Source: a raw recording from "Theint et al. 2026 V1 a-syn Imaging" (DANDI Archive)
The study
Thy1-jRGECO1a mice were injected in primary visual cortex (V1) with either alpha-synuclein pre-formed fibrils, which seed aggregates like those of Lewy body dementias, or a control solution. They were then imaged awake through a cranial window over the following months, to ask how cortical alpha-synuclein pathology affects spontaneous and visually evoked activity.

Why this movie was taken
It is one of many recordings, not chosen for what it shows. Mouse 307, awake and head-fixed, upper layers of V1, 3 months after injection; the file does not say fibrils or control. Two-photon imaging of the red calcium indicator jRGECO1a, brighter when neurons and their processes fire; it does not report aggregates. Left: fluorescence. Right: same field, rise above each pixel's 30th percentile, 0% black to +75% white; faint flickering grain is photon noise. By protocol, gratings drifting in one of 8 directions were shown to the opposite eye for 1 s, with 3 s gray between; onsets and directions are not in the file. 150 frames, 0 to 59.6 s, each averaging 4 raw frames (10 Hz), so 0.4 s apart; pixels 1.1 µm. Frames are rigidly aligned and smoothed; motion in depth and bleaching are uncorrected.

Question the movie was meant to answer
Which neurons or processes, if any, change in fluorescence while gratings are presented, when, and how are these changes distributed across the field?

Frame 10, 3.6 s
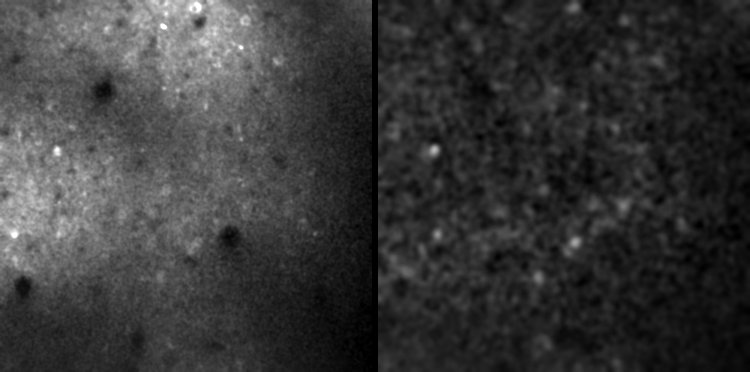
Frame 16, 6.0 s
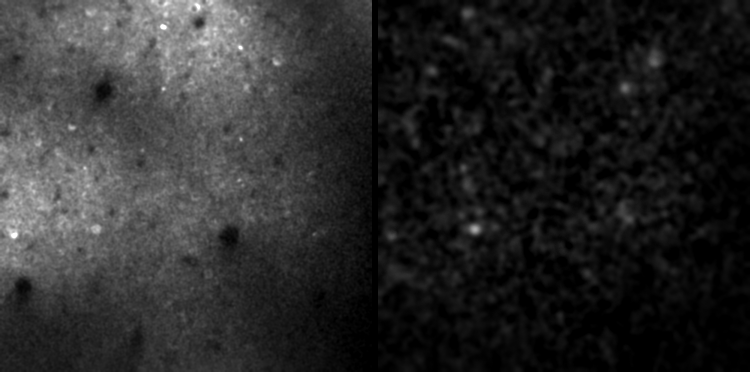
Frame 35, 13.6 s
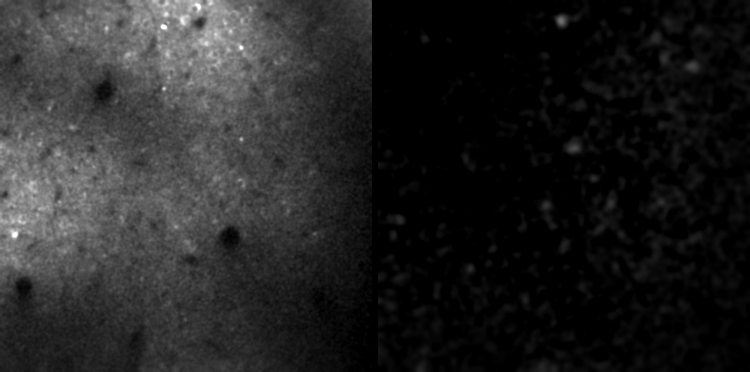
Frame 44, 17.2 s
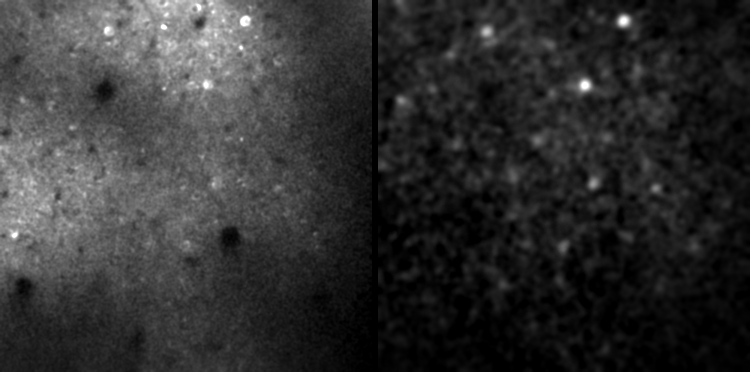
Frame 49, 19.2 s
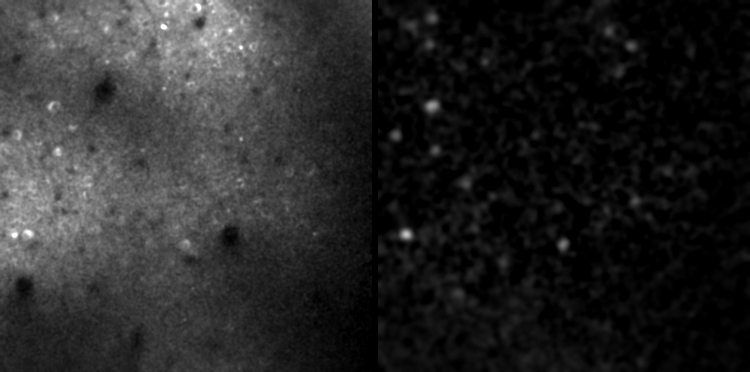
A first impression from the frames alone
One soma is visible almost only in the last moments before the expected dip. In the sheet frames this soma stands out at 3.6, 23.6, 28.0, 35.6, 44.0, 56.0 and 59.6 s. All of these fall in the same 0.4 s slice of a 4 s cycle, just before the expected dip. It is otherwise only faint (52.8 s), although most sheet frames sample other phases. It stays visible at 44.0 and 56.0 s when nearly everything else is at or below baseline, so it is not following field brightness. It is a further late-phase neuron beyond the opening cells. Inference: it could report grating end, a preference for gray, release from inhibition, or anticipation, since a fixed 4 s schedule is predictable. If the dip follows grating onset, this cell fires before the stimulus, and anticipation or gray preference becomes more likely than a visual response. I compared only the sheet frames, not the full trace.

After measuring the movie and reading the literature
A neuron fires once per grating cycle
One brain cell in a mouse's visual cortex lights up at about the same moment in 12 of 15 four-second stimulus cycles and not in a one-minute black-screen recording of the same spot; a response to the moving stripes or to their disappearance is the simplest reading, but the missing stimulus times leave prediction possible.

The cell's rhythm is confirmed; its cause is not. The deciding tests, a stimulus log or omitted gratings, cannot be run on these files.

Read from every frame, the soma inward of the touching edge pair exceeds +24% at the late phase in 12 of 15 cycles, against 2 of 15 at other phases. A stricter neuropil-subtracted count passes only 5 of 15, so several events are small. Folding at 4.0 s gives F=10.8, against at most 3.65 for other periods, and none of 20,000 jittered traces matched it. Odd and even cycles agree. The response runs from about 3.2 to 4.4 s and peaks at 4.0 s, so it is not one 0.4 s slice. Nor is the cell alone: 31 of 184 spots are locked and it ranks fourth.

Processing is an unlikely source. Averaging four raw frames cannot create a ten-frame period, and I used the fluorescence panel rather than the percentile-based one. Sharpness and field brightness do not explain the rhythm and lateral shifts are negligible. Clipping at peaks only hides amplitude. Cycle-locked eye movement or running is untested.

In the one black-screen clip where the same soma can be followed, 0 of 15 four-second windows pass +20%. Across that field 1 of 195 spots locks, against 34 of 184 with gratings by the same test. So the rhythm belongs to the grating session. That control does not separate a visual response from anticipation, since nothing was predictable there.

Does the cell lead the stimulus, as the reader suspected? In mice 641 and 758 a field crest, sharp soma firing and a trough follow in order. Mouse 307 can be laid over them by its locked somata with a 5-6 bin shift, target left out, which places the target after the crest and before the trough, in the evoked window. Against this, the field-wave match (r=0.85) does not beat jittered data (p=0.09), bootstraps spread over 3-7 bins, and at a 5-bin shift 0 of 23 and 1 of 16 sharp cells in the other mice peak so late. That leans toward an offset or late response, or a faulty alignment.

I commit to a visual response, ON or OFF, at about 82%. Grating-driven neurons in this mouse line are standard, and gray-onset, ramping and late flash responses are known in V1. What would be new is only the late phase, which has no stimulus reference here. The source paper could not be opened. One cell in one mouse of unknown treatment says nothing about alpha-synuclein.

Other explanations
(1) Gray preference or release from inhibition, about 9%: the cell peaks as the field falls; against, amplitude does not track dip depth (r=-0.08 over 14 cycles) and 3 s of gray would predict a longer response. Not excluded. (2) Anticipation, about 6%: fixed schedule; the black-screen silence fits it equally well, since nothing was predictable there. Against: its phase is shared with other locked cells and, under an uncertain alignment, falls in the evoked window. Not excluded. (3) Axial motion, arousal or eye movement locked to the cycle, about 2%: lateral shift, sharpness and field brightness do not explain it; pupil and running are not in the file. (4) Chance, <1%. (5) Alpha-synuclein effect: untestable here, treatment unknown and aggregates not imaged.

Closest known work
Nearest: PMC6181368 (opened), Thy1-jRGECO1a mice, V1, 2-photon, gratings in 8 directions; many responsive cells, half-decay 110-180 ms. Same indicator, area and stimulus; differs in having stimulus times and no fibril injections. What is left as new is only this cell's late phase, which cannot be referred to the stimulus. PMC10849505 (opened): passive mouse L2/3, cells active about 300 ms after gray onset and cells ramping to the end of gray, present before training; differs in an 1.8 s sequence cycle. PMC4537103 (opened): awake mouse V1, late response hundreds of ms after a grating flash lasting about 2 s; differs in stimulus and duration. PMC7973048 (opened): persistent or delayed V1 activity after cues in conditioning. PMC5519560 (opened): neuropil and soma responses to gratings in V1. PMC6971207 (opened): not informative on offset. Searches for offset responses found no closer open paper.

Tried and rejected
Absolute phase from raw frame numbers: no fixed delay from recording start shared by mice. Fixed direction order: lag-8 trial correlation 0.15 here, 0.04-0.05 in the other mice, too weak. Trial-wise link to dip (r=-0.08) or crest (r=-0.34): none claimed. Field-wave alignment as proof of stimulus timing: withdrawn, p=0.09 against jitter, although the wave itself is locked (p=5e-4). Additive monitor leak as cause of the dip: vessels and dark right edge dip by about the same fraction (5-6%) as tissue, which argues against a constant added light but also does not show the dip is neural.

